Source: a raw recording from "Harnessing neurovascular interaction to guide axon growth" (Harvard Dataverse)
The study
The authors grow microvessels from human brain endothelial cells (hCMEC/D3, unlabelled) and GFP-labelled human brain vascular pericytes in collagen/hyaluronan hydrogels inside microfluidic devices, and test their barrier function. No neurons or axons are described in this assay.

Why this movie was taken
It is one of several stage positions recorded in the barrier assay. 4-kDa FITC-dextran is perfused through the gel, outside the vessels; other recordings add thrombin as a control. The file name indicates a high-hyaluronan gel, read as grown without flow, and names no thrombin. Cells, dye and culture age (day 5) are inferred from the paper; pump rate and perfusion onset are unrecorded. Grey is 488 nm fluorescence: GFP (bright cells) and dextran (diffuse) share one channel, and places with less dye, such as dye-excluding cells or lumens, look darker. Single confocal plane, 39 frames, 92.7 s apart, 0 to 58.7 min from frame 1; 0.82 µm/pixel. Images are smoothed and shrunk, with fixed contrast (gamma 0.7), and not registered, so gel or focus drift can move cells or take them out of the plane. Horizontal seams and abrupt view changes are artefacts. The field was not chosen for its content and need not contain a lumen.

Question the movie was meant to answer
How does dextran fluorescence inside any microvessel lumen compare with that in the surrounding gel over time?

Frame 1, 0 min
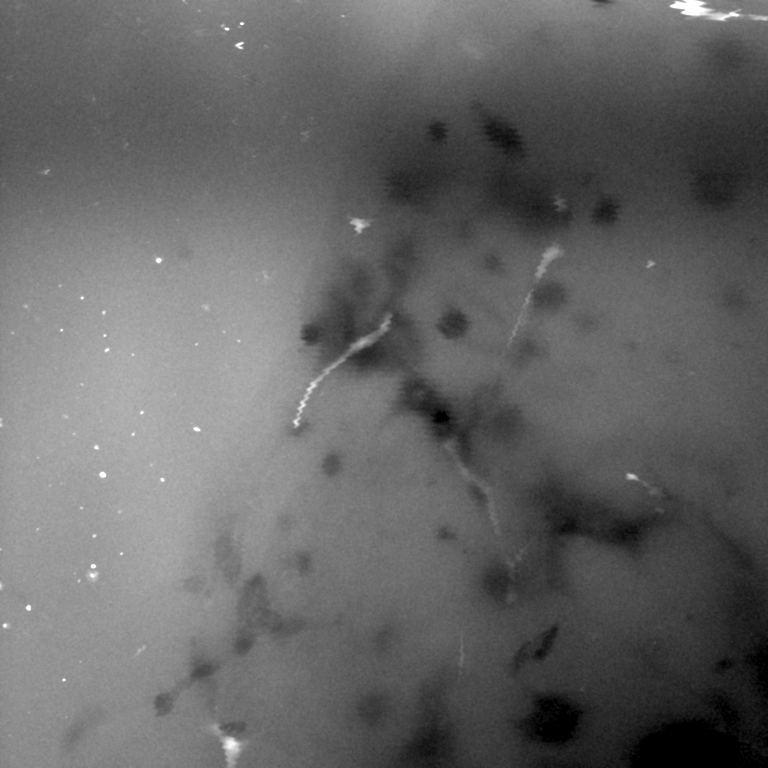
This gel is a reduced model of the brain's microvascular wall. Unlabelled endothelial cells assemble into tubes in collagen/hyaluronan, and GFP-expressing pericytes settle along them. In brain capillaries, endothelial tight junctions seal the path between cells and pericytes help to maintain that seal. Here the test runs from outside in: 4-kDa FITC-dextran, small enough to diffuse through the gel, reaches the vessels' outer surface. An intact wall should keep a connected lumen poorer in dye than the gel, while leaky junctions should let the two converge.

Dextran has already entered the gel, so this is not a dye-free baseline. It is richest on one side and falls off across the cell-containing region, probably because it is still spreading from a supply channel, although uneven illumination could contribute. The pericytes show mainly as long, thin GFP-positive processes, as expected of spread cells, with few cell bodies in this plane; the jagged edges are a scan artefact. One process runs past the side of a large rounded dye-poor cell and thickens beyond it. Rounded dye-poor spots are probably unlabelled endothelial cells, single or clustered. A broader, branched dye-poor band lies beside a short GFP-positive process and could be a vessel segment, but a single plane cannot separate a sealed lumen from solid cell bodies. Its contrast with the nearby gel is the one to follow.

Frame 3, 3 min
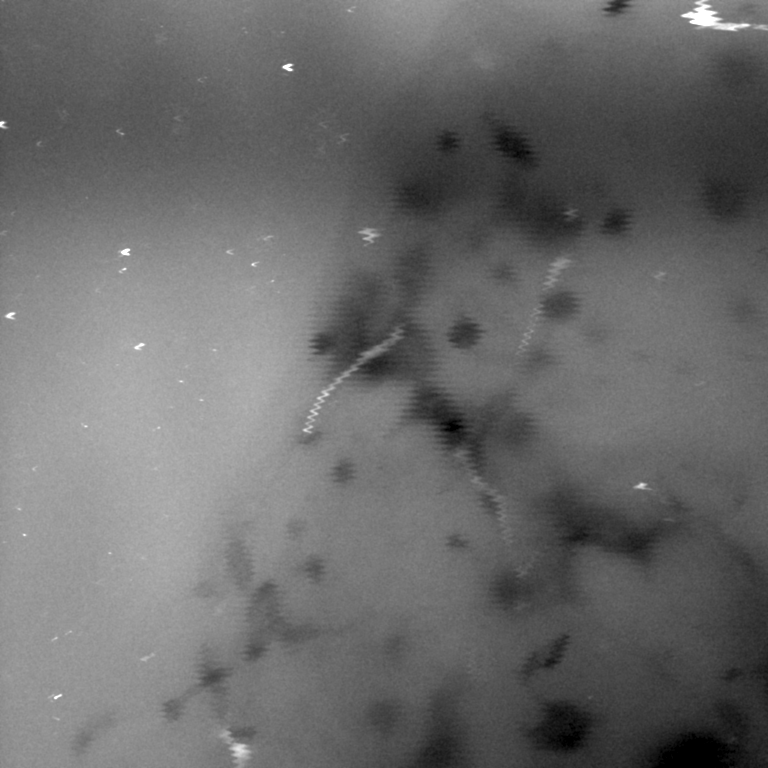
Dextran is still spreading into the gel. At the dye-poor end the signal has risen by roughly a third in three minutes, and by much less beside the branched band, while the dye-rich side has not brightened. A rise that is greatest farthest from the supply fits inward diffusion better than a change in illumination. In water a 4-kDa dextran diffuses roughly 200 µm in this time, so a gradient across this field should take tens of minutes to flatten. The band stays clearly darker than the gel, which fits a wall that holds dye back, but solid endothelial bodies would look the same, and three minutes is too short to judge leak.

The bright specks on the dye-rich side take up new positions in every frame, whereas the cells keep their arrangement. The specks are therefore probably carried in liquid, which supports a fluid-filled supply channel beside the cell-bearing gel. The pericytes and dye-poor cells shift together, so the gel or stage drifted and no cell visibly migrated. One faint pericyte process near the dye-poor end of the gel fades, more likely by leaving the focal plane than by retracting.

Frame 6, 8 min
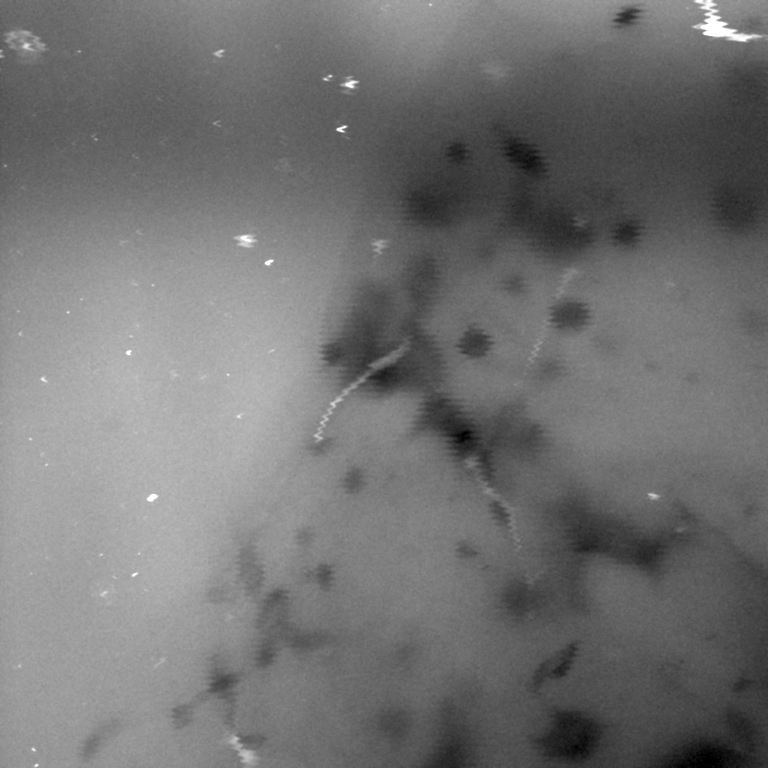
The dye-poor band still excludes dextran at eight minutes, although dye around it continues to rise: the gel beside the band is several per cent brighter than at three minutes and the dye-poor end about 15% brighter. No plume of dye enters the band from any point along its edge. An intact endothelial wall would do this, but so would solid cell bodies, so barrier function is not yet shown.

Several GFP-positive pericyte processes have dimmed since the start. The one at the band has lost nearly half of its brightness above its surroundings, and the thick part beyond the large rounded cell more than half, while the strand along the band's narrow tail holds its contrast. Bleaching or rising dye should affect the tail strand too, so the focal plane is probably shifting through the gel rather than processes retracting, though brighter dextran also makes weak GFP harder to see. The tail strand suggests that a pericyte lies against an endothelial strand, as pericytes do on brain capillaries, although one plane cannot prove contact.

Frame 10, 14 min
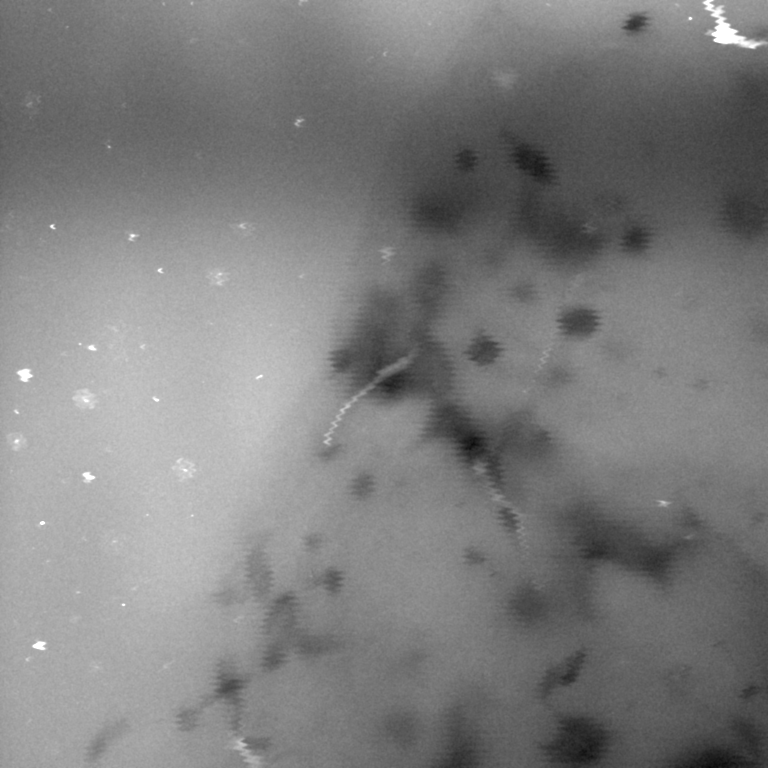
Cells in the dye-poor band keep dextran out through 14 minutes, with no bright inlet or filling front, even though the gel around them has brightened by a further 10% or more since eight minutes and dye still gains most at the far end. A freely open, water-filled space a few tens of micrometres wide should equilibrate with 4-kDa dextran in seconds to a minute, so something must be excluding the dye. That could be an endothelial wall around a lumen, or simply the plasma membranes of packed cells, which dextran hardly crosses. Isolated rounded cells have nearly the same darkness relative to their gel with no lumen at all, so this persistence alone cannot measure junction tightness.

The pericyte processes keep their courses and attachments as the whole group drifts together, showing no resolvable migration or retraction. The thin strand beside the rounded cell nearly disappears at 11 minutes but is continuous again at 12, a scan-jitter effect. Beneath that flicker, the thick segment beyond the cell and the process at the band are still slowly losing GFP contrast, which fits continued focal drift against rising dye.

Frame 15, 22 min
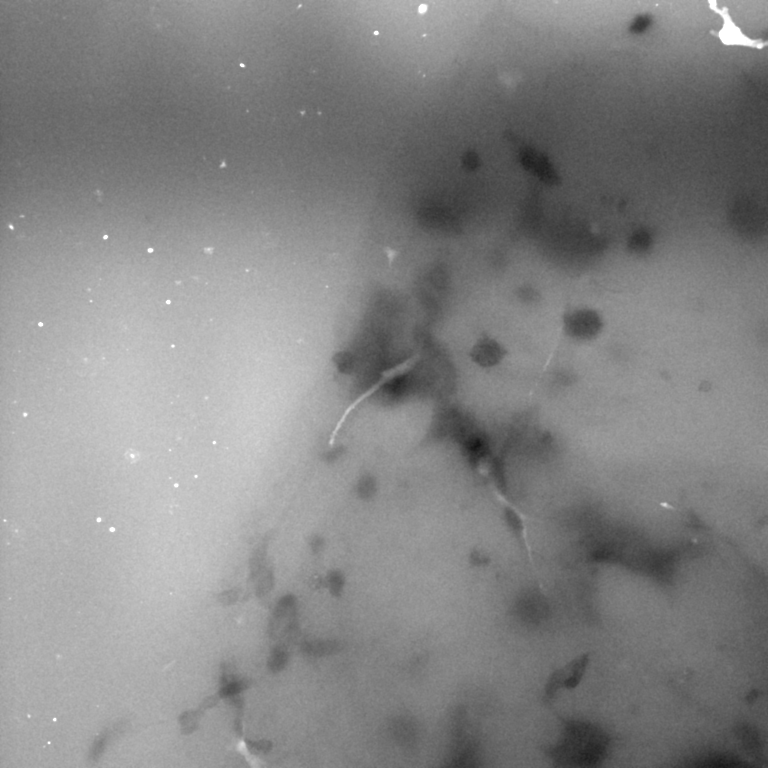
Dextran exclusion holds through 22 minutes while dye keeps spreading: the gel around the band has gained roughly another 13-15% since 14 minutes, and the dye-poor end about 20%, yet no plume enters the band. Scan jitter subsides across the cells between 17 and 19 minutes, so their outlines are now readable. A distinct rounded cell sits at the band's outer margin, and a small spindle-shaped one lies along its tail. At least part of the band is therefore probably solid endothelial cell bodies, whose membranes exclude dextran whatever the state of their junctions. A lumen deeper inside remains possible.

The pericyte process along the tail now appears as one smooth, thin strand passing that small cell, and the thin strand beside the large rounded cell is continuous too, supporting jitter rather than remodelling as the cause of the earlier breaks. The thicker segment beyond that cell, bright with GFP at the start, now barely exceeds the dye-filled gel.

The step in dye at the gel's edge narrows only slightly although the gel is filling. Diffusion is therefore not the whole explanation for it; lower dye capacity in the gel or uneven illumination may help to maintain the step.

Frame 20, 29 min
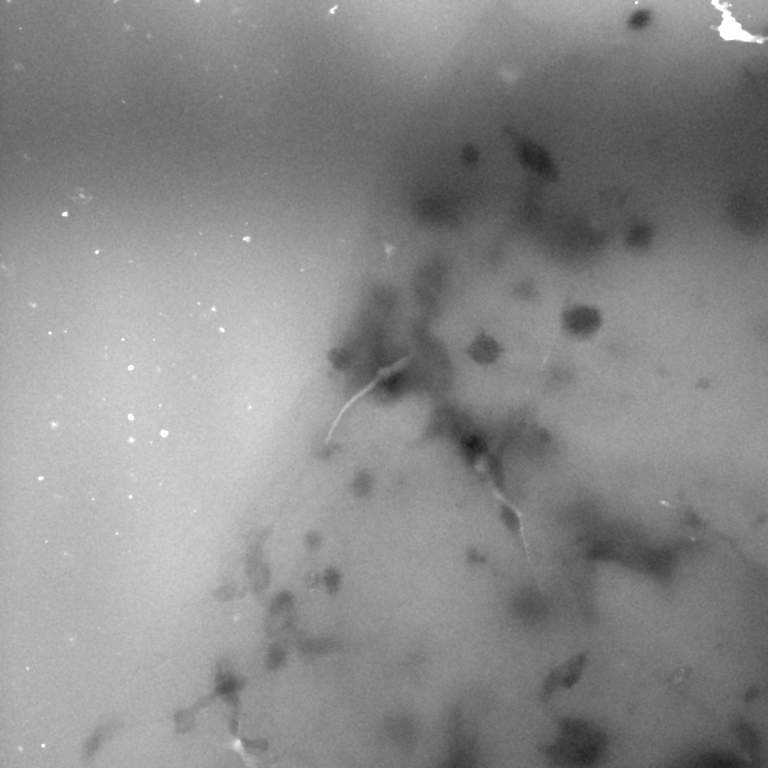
Dextran exclusion reaches 29 minutes without a resolvable leak. Dye is still accumulating, by roughly 5-10% since 22 minutes and more slowly than before, but the dye-poor band stays darker than its surroundings and no bright front enters it. Part of the band remains at about half the gel's signal, so the contrast has kept pace with the rising dye. Isolated rounded cells exclude dye as well, so intact plasma membranes are enough to explain the result, and it still says little about endothelial junctions.

One rounded cell near the band carries short projections around its edge, present even in jitter-free frames. They are probably small membrane protrusions on a poorly spread, unlabelled cell, perhaps an endothelial cell that never joined a tube. They do not visibly lengthen, and the cell does not migrate. Its interior has begun to pale relative to the gel, while its larger neighbour grows relatively darker; opposite changes in neighbours fit a moving optical slice better than general dye entry.

Beside that larger cell, the thin GFP strand shows less of its length, and the segment beyond the cell, GFP-positive at the start, is now slightly darker than the gel along the same course. A process that displaces dextran would turn dark once its GFP was dimmer than the dye around it. The pericyte process therefore probably runs past the cell rather than ending on it.

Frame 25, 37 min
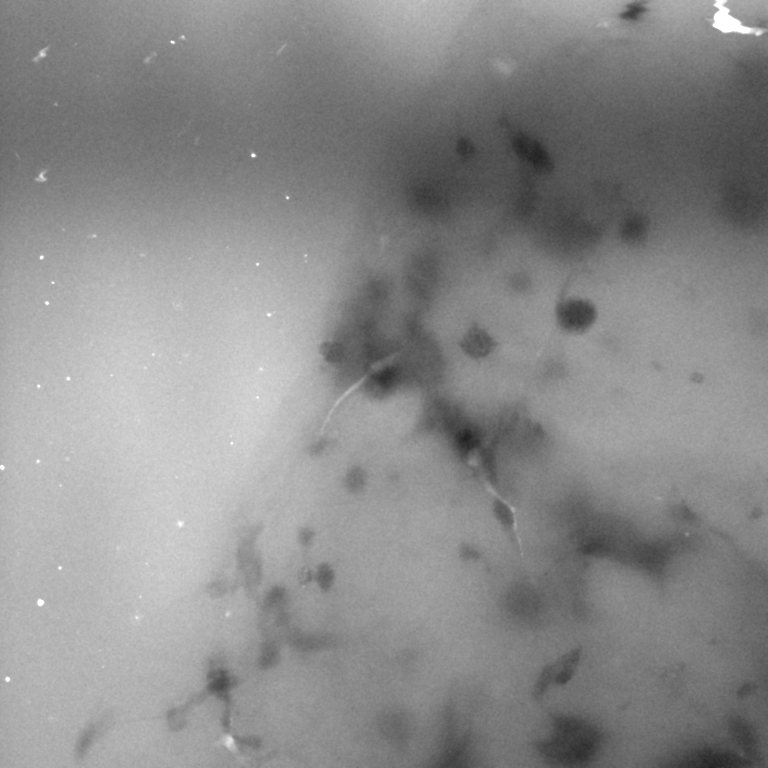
Cells in the dye-poor band still exclude dextran at 37 minutes. The gel has gained only about another 5-8%, so dye is approaching a plateau, and no inlet or filling front appears. Whether the block is sealed junctions around a lumen or the membranes of solid cell bodies remains unresolved.

The rounded cell beside the band keeps its short side and upper projections, giving it a slightly diamond-shaped outline, but none extends measurably. Its interior continues to pale while its larger neighbour darkens relative to the gel. In the same interval the GFP-positive process at the band fades along its outer length, and a small bright structure at the gel edge fades too, whereas the strand along the tail keeps its contrast. The strand beside the larger rounded cell weakens on one side while the segment beyond the cell becomes clearer as a dye-poor line. Loss of GFP could unmask a process as a dark shape in the dye, but uniform bleaching would have dimmed the tail strand too, so slow focal drift is the simpler main explanation. No cell visibly migrates.

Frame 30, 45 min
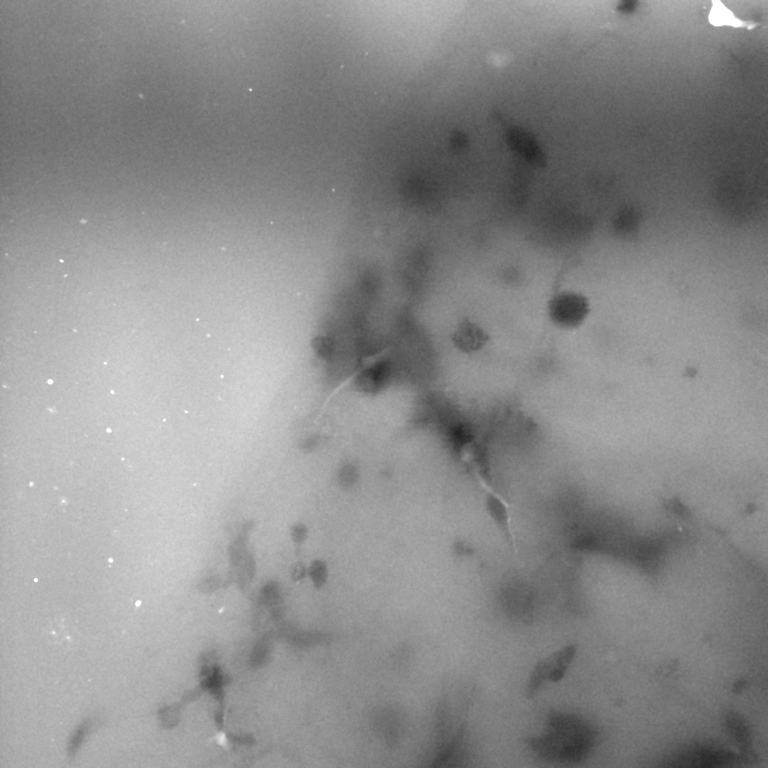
Cells in the dye-poor band keep excluding dextran through 45 minutes. No dye front crosses into the band, and the gel near it is now nearly steady, rising by only a few per cent at most since 37 minutes, so there is still no sign of bulk leakage, though a sealed lumen remains unproven.

The rounded cell with projections has become distinctly paler and mottled, the continuation of a slow change under way since roughly 20-29 minutes, while its larger neighbour has grown darker relative to the gel. Dextran entering through a damaged membrane would probably fill the cytoplasm more evenly, and uptake into vesicles could give patches. More likely, the focal plane now grazes the cell's folded surface, where dextran-filled gaps alternate with dye-free cytoplasm. The pericyte process at the band is fainter again and the rounded cell beneath it clearer, which fits that slow focal drift. The cells shift together, so none visibly migrates.

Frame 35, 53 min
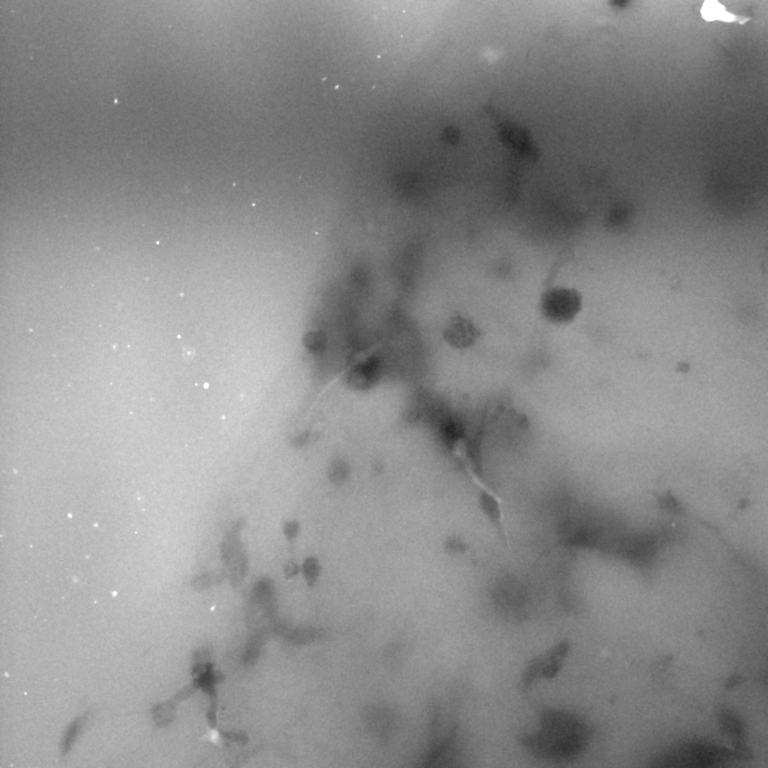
The dye-poor band still excludes dextran at 53 minutes, with no inlet or filling front and little change in the gel beside it. Slow focal drift is revealing more of its makeup. The side branch by the tail, previously a blur, has gradually resolved into a narrow strand and small rounded lobes, while the pericyte process at the band fades slightly further along its outer length. More of the band therefore looks like clustered endothelial cells, whose membranes would exclude dye without any sealed lumen.

The mottled cell stays mottled but becomes hardly any paler, which argues against dextran steadily flooding a damaged cell.

Beside the larger rounded cell, the far-side segment is now clearly a dye-poor process, while the thin GFP strand on the near side has almost vanished. The dark process follows the very course on which a GFP-positive one ran at the start. It is therefore probably the same pericyte process, now showing mainly as a dye-displacing shape, or an unlabelled process lying directly along it in a neighbouring plane; an outgrowth newly extended by the rounded cell is less likely. No cell visibly migrates.

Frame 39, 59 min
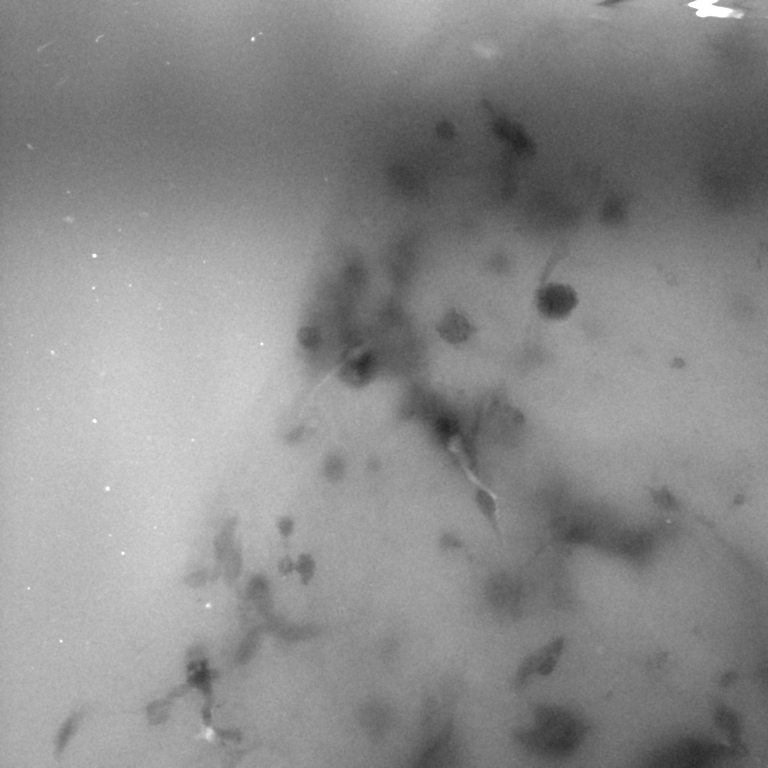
The dye-poor band keeps dextran out to the end of the recording, at 59 minutes: no front crosses its edge and the gel beside it has reached a near-plateau. The cells therefore show no visible bulk leak, but no connected lumen has been identified, so this field cannot show whether endothelial junctions or simply the membranes of solid cell bodies hold the dye back. A slow or small leak could also be missed.

The rounded cell beneath the pericyte process at the band stands out a little more clearly, with a dark core and paler margin, adding to the evidence for clustered, probably endothelial, cells. The process itself dims slightly more along its outer length, while the dye-poor process passing the large rounded cell becomes clearer, consistent with continued focal drift. The pericyte strand along the tail keeps its course beside the small spindle-shaped cell, and the mottled cell does not fill further. No cell visibly migrates or loses its dye exclusion.

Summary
This gel models a brain microvessel wall: unlabelled endothelial cells should form sealed tubes, GFP-expressing pericytes settle along them, and 4-kDa FITC-dextran tests the wall from outside. Dextran was already in the gel at 0 min, richest beside what is probably the supply channel, and it kept spreading inward. The signal rose about one and a half to two times in the gel around the band and nearly threefold at the dye-poor end, against only about a quarter in the channel. Roughly three-quarters or more of the rise came by 29 min, and it was close to a plateau by 45 min. These ratios are approximate, because the detector's zero level is unknown.

The branched dye-poor band stayed darker than adjacent gel throughout, with no plume or filling front. Its darkest parts became somewhat paler, but so did a rounded dye-poor body at the far end, and out-of-focus haze from the brightening gel is the simplest cause. From 22 min, and especially 45–59 min, parts of the band resolved into rounded, probably endothelial, cells whose membranes alone could exclude dextran. Several GFP-positive processes faded, most steeply in the first 8 min, while the tail strand kept its contrast, favouring focal drift over uniform bleaching. The cells drifted together and moved apart coherently by 2–3% between 19 and 59 min, as gel deformation or tilt would do. No single cell clearly migrated.

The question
The movie answers this only partly, for dye-poor structures, and not at all for a proven lumen. At 0, 8, 29, 45 and 59 min one broad part of the band held about half the signal of nearby gel. Dextran therefore did not visibly equilibrate across it, although the dye outside rose substantially. A small or slow leak cannot be excluded. Isolated cell bodies also stayed dark, so persistent darkness does not test junctions. In a thrombin-treated, low-hyaluronan field of the same dataset, a tube-like dark segment likewise remained at about two-thirds of the gel signal after an hour, so darkness alone does not show an undisturbed barrier. Monolayers of this cell line are only moderately restrictive, with low claudin-5 (PMC7449095), so a tight seal should not be assumed. No frame shows a continuous dark lumen enclosed by a wall, and the 45- and 59-min frames favour clustered cell bodies in at least part of the band. The field therefore gives no permeability value and no verdict on junctions. A z-stack with an endothelial marker, and intensity measured inside a confirmed lumen, would be needed.

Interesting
1. One rounded cell with short projections turned gradually paler and mottled, from about 20–29 min until about 45 min, while its larger neighbour became darker relative to the gel. Vesicular dextran uptake or early damage is possible, but I favour an optical slice grazing a folded surface (moderate confidence). A z-stack with membrane and viability dyes, or repeating at 4 °C to slow endocytosis, would test this.

2. A process passing the larger rounded cell reversed its contrast: GFP-positive at 0 min, level with the gel near 22 min, and dye-poor by 29–59 min along the same course. It is probably one pericyte process whose GFP left the focal plane while rising dextran outlined its volume, or a pericyte process lying along an unlabelled endothelial one (moderate confidence). Most of its GFP contrast went in the first 8 min, when local dye had risen only about a fifth, so rising dye alone is not enough. A z-stack before dye, dextran in a second colour, and CD31 staining would separate these.

3. A GFP-positive process runs along a small dye-poor spindle-shaped cell at the band's tail (22–59 min). This suggests pericyte–endothelial contact, without proving it (moderate confidence). Endothelial labelling, N-cadherin and basement-membrane staining, and high-resolution stacks would test it.

